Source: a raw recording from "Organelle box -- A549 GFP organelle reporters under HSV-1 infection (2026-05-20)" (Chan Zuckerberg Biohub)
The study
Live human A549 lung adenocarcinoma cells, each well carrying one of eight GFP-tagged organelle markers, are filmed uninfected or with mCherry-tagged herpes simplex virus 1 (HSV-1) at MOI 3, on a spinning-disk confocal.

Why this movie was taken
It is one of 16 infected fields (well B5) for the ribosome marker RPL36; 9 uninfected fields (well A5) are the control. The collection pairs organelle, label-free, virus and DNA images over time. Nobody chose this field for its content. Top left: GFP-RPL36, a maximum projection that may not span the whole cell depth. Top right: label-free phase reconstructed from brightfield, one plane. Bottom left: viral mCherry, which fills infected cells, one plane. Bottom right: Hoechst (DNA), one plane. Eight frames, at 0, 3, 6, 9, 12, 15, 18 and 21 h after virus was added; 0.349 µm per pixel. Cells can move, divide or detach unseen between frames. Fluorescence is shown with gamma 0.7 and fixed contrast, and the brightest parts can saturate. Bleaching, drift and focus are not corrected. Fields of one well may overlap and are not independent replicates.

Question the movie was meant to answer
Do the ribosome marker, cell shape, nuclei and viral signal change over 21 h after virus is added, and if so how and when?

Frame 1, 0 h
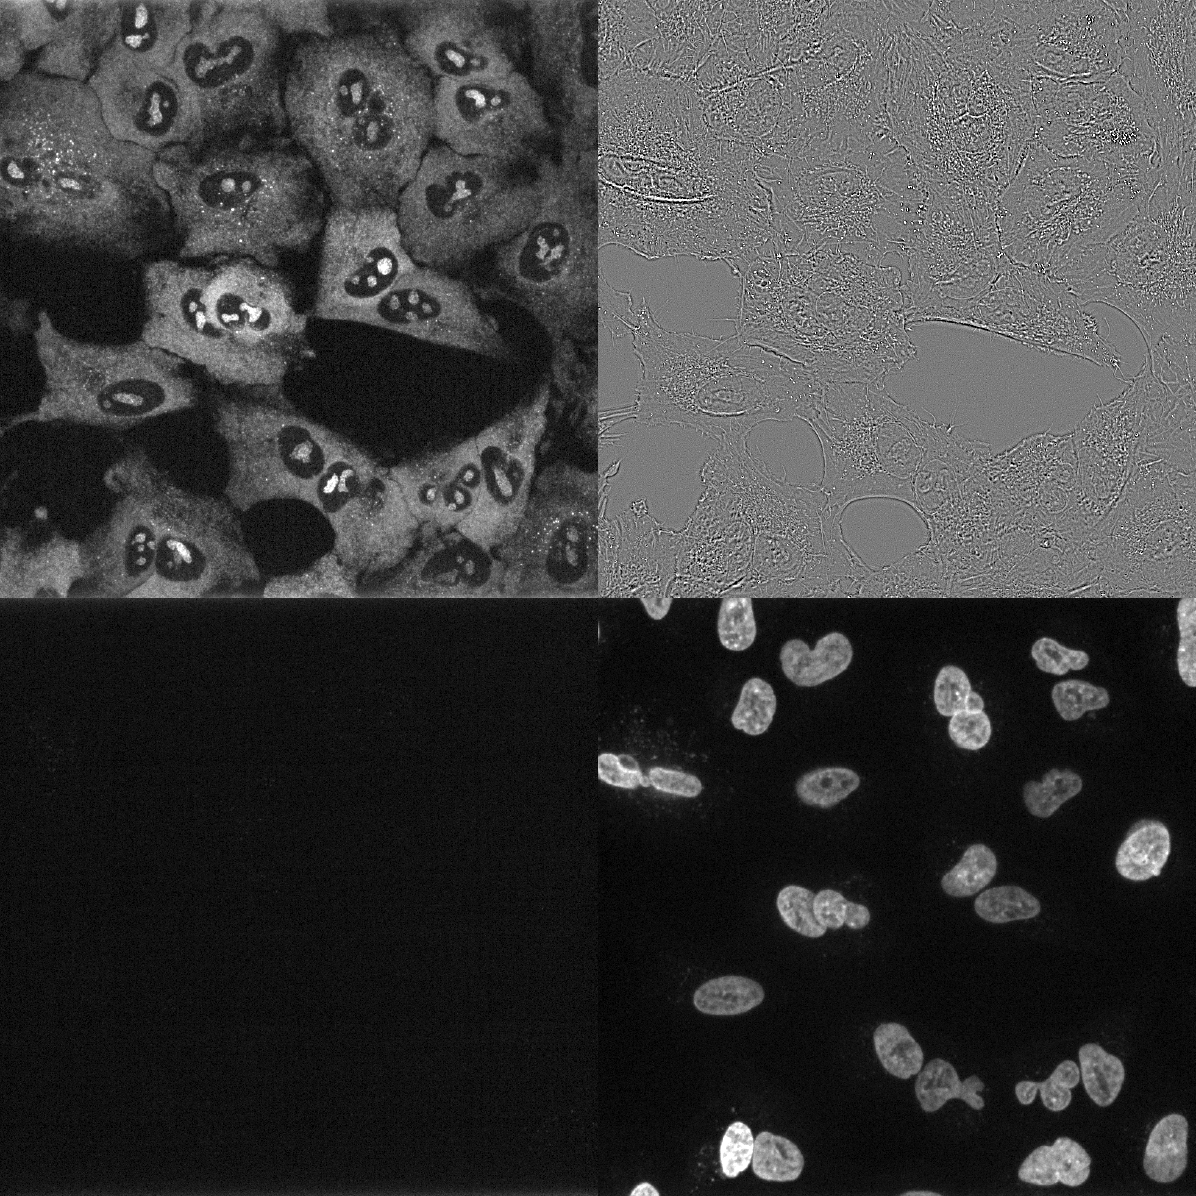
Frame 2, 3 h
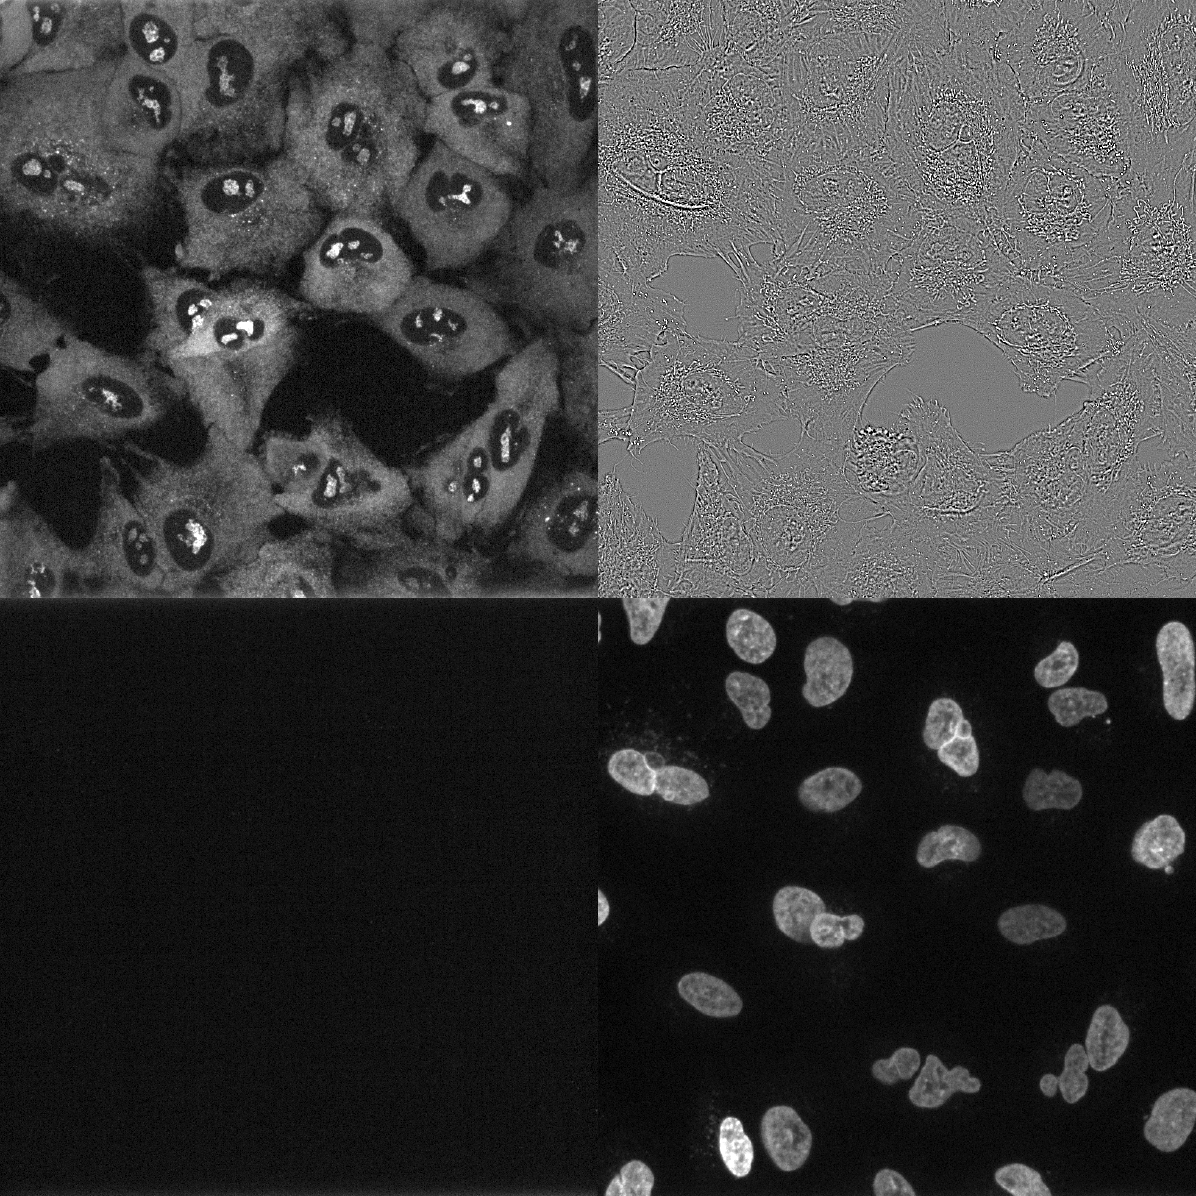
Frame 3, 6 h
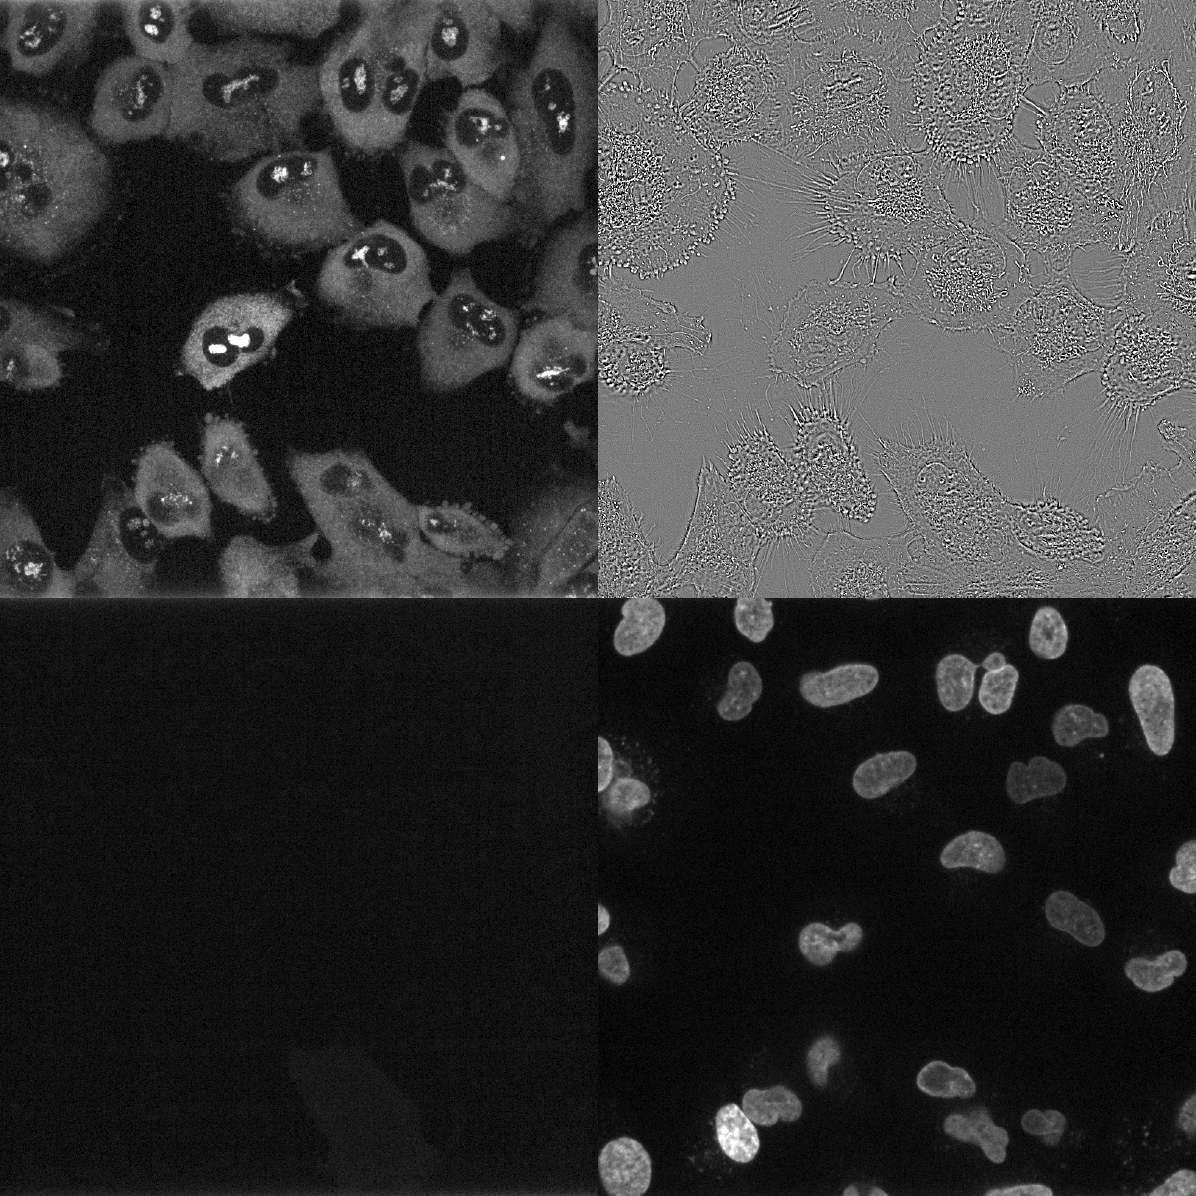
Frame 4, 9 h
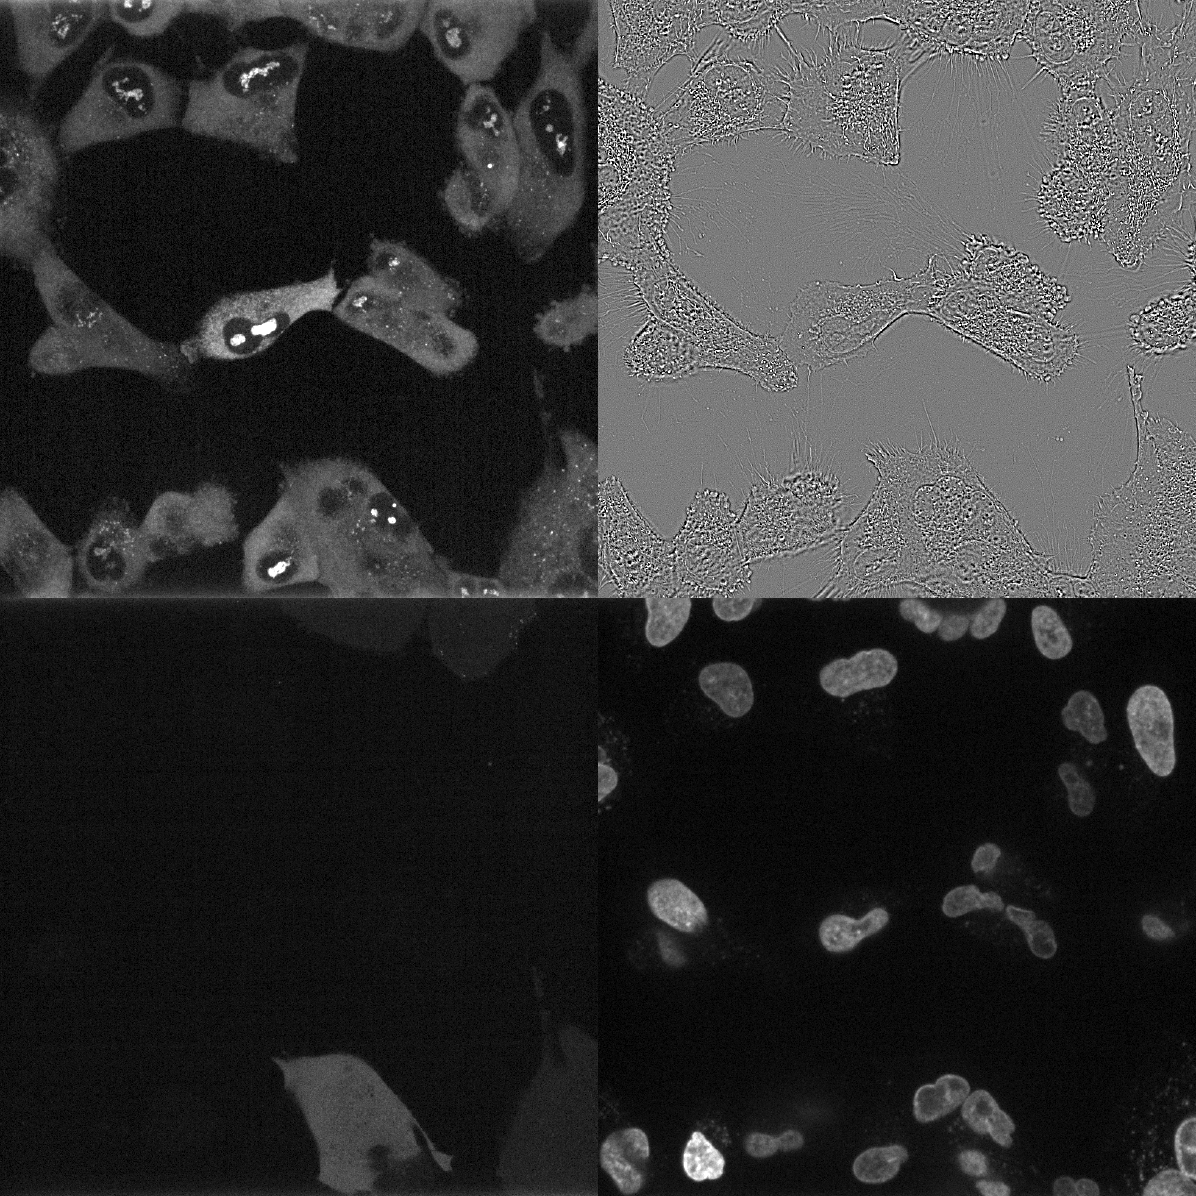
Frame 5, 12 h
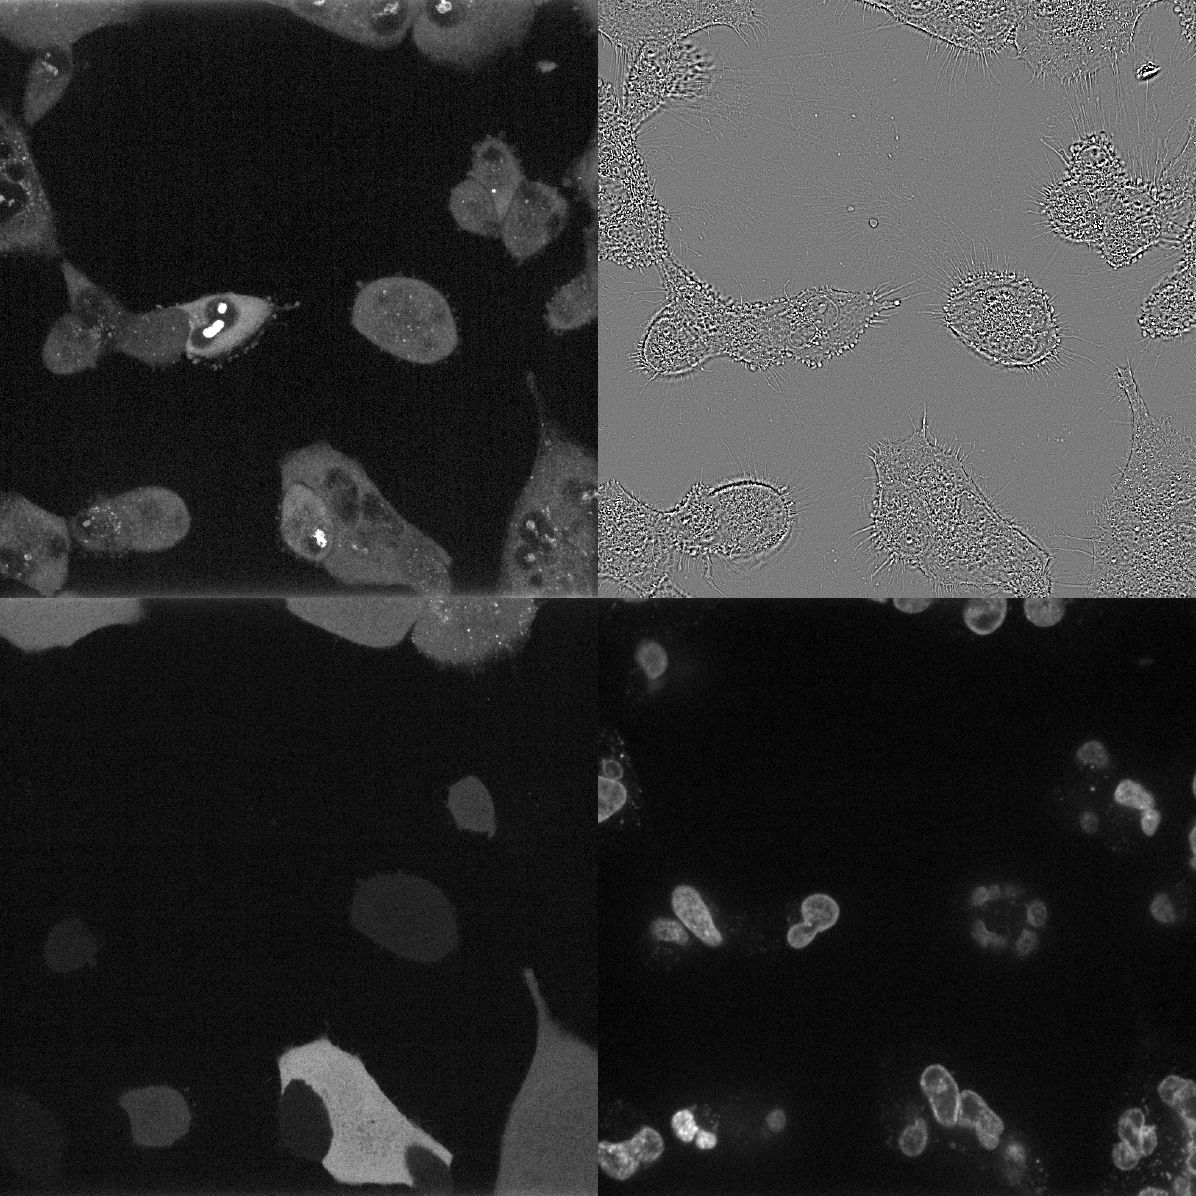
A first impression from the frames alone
Nucleoli shrink and cells retract across the sheet hours before most cells show any viral reporter. Seen: at 3-6 h many nucleoli become ragged, small or strand-like and cell margins pull in, while mCherry is visible in one cell at 6 h and a minority at 9 h. The notes report neither change in uninfected fields. Established: incoming tegument proteins and immediate-early products act before later expression. Inference: RPL36 loss from nucleoli may be an early, low-dose virion effect, or a response to secreted factors, inoculum or defective particles in cells not yet expressing virus.

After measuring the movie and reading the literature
Nucleoli thin before the viral reporter shows
In lung cells given herpes virus, the ribosome factories in about a third of the still-dark nuclei are abnormally thin by 6 hours, before the virus's red reporter is visible, most likely because these cells are already infected and the reporter appears late.

What could not be tested comes first. No inactivated virus, mock inoculum, early-protein stain or second well was filmed, so the trigger is unknown. The one per-cell prediction test was null: among 37 linked dark nuclei, nucleolar state at 6 h did not predict which were red at 9 h.

A nucleolus is where ribosomes are assembled, and GFP-RPL36 fills it. In infected fields the compact nucleolar area falls from 0.103 of the nucleus at 0 h to 0.084, 0.069 and 0.064 at 3, 6 and 9 h; uninfected fields stay at 0.094-0.101. The bodies also become thinner. Among reporter-negative nuclei, 23 of 67 at 6 h and 24 of 52 at 9 h lie below the control 5th percentile, against 4 of 66 at 0 h. That is a third to a half, not 'most', and only 8 of 61 at 3 h. The pattern is in 3 of 3 infected fields of one well and 0 of 3 controls.

Three corrections follow. Cell area has not retracted at 3 h; it shrinks from 6 h. Fragmentation is not shown: piece count and perimeter do not differ at 6 h, and they differed at 0 h. Early loss of RPL36 is not shown either: a coarser threshold finds no area loss, and integrated nucleolar signal falls only later. Nucleoli look brighter mainly relative to a dimming cytoplasm.

Could projection make this? Partly. In rounded cells it lays cytoplasm over the nucleus and exaggerates the effect from 6 h. At 3 h nucleoplasm contrast equals control while nucleoli are already slightly thinner.

The ordinary explanation fits best, at about 75%: the dark cells are infected and the reporter lags. Red-positive area among remaining cells rises from near noise at 6 h to 30-42% at 9 h and 98-100% at 21 h in all three fields (panels). One cell, followed by hand, kept intact nucleoli to 12 h, had lost them by 15 h with no measurable red, and was red at 18 h; its identity between 12 and 15 h is inferred. Many cells detach, so survivors may be a selected group, and a bystander response is disfavoured rather than excluded.

The record has no paper. Nucleolar remodelling by HSV-1 is established. The nearest opened paper puts ribosomal proteins in nuclear VICE domains by 8 h, with 5.8S rRNA there by 4 h, in fibroblasts. Shape change ahead of a late mCherry is also known. What remains is the live timing of RPL36 thinning against a reporter in A549 cells, a practical reminder that reporter-negative need not mean uninfected.

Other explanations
1. Incoming-virion effect without new viral gene expression: about 10% as the main driver. Fits a small 3 h change; cannot be separated here. 
2. Bystander response (secreted factors, defective particles): about 8%. Against: nearly all surviving cell area later turns red; the 1 hand-followed cell kept intact nucleoli among changed neighbours to 12 h, though a single cell could simply be less responsive. Not excluded for detached cells. The null prediction test is compatible with it. 
3. Inoculum or well effect: about 5%. No mock inoculum and one well per condition; groups matched at 0 h in area fraction but not in piece count or perimeter. Progressive change argues against a one-time disturbance but does not exclude it. 
4. Projection, focus or threshold: about 2% as the sole cause. Overlaid cytoplasm raises nucleoplasm/cytoplasm at 6 h (0.352 vs 0.301) and 9 h (0.445 vs 0.302), and it can inflate the later effect. At 3 h that ratio is equal (0.294 vs 0.301) while area and thickness are already lower. 
5. Dim reporter under the display floor: a version of the best explanation. Median red excess over all cell area was 0.65-1.04 grey levels at 9 h against -0.04 to 0.52 in the one control field tested; weak and not limited to dark cells.

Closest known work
Nearest: PMC12204162 (opened in passages). HFFs, HSV-1 MOI 5: ribosome biogenesis factors and all six ribosomal proteins examined move to nuclear VICE domains by 8 hpi; 5.8S rRNA is there as early as 4 hpi; HSV-1 is said to disrupt nucleolar phase boundaries. Same: remodelling of ribosomal proteins within 4-8 h. Different: fixed fibroblasts; in the passages read, no RPL36, no reporter lead, no retraction. 
PMC3019417 (opened, whole short text): redistribution of nucleolin, B23 (UL24-dependent), fibrillarin, UBF and Pol I; not live and not ribosomal proteins. 
PMC2885023 (opened in passages): UBF recruited to replication compartments. 
PMC8303250 (review, opened in passages): cites Belin 2009 on ribosome biogenesis changes without loss of rRNA transcription; Belin 2009 itself not found, not read. 
PMC7948757 (opened in passages): ICP0/gC reporter; rounding usual when late gC-mCherry appears, shape changes initiated at the stage before; large cell-to-cell spread. Same: shape can lead a late reporter. Different: no nucleoli. 
PMC10374626 (opened in passages): single-cell HSV-1, reorganisation from 6 hpi in HeLa and a bystander p-ERK effect; fixed, no nucleolar lead. 
Left as new: only the live timing of RPL36 nucleolar thinning relative to an mCherry reporter in A549.

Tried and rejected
Coarse threshold at 1.3x cytoplasm: no area difference at 3-9 h, replaced by a half-maximum threshold; the choice followed a null result, so the finding depends on the measure of compact nucleolar body. Fragment count, perimeter/sqrt(area), solidity: no difference at 6 h; 0 h baseline differed for count and perimeter. Linking 6->9->12 h to predict reporter onset: null. Blind gallery made but not scored, not used. First script printed nothing. Transcription-inhibition analogy searched, kept out as speculation. Not run: hand tracking of every dark changed cell to its later reporter state, and repeating the 6-9 h test on nuclei with undiminished nucleoplasm contrast.

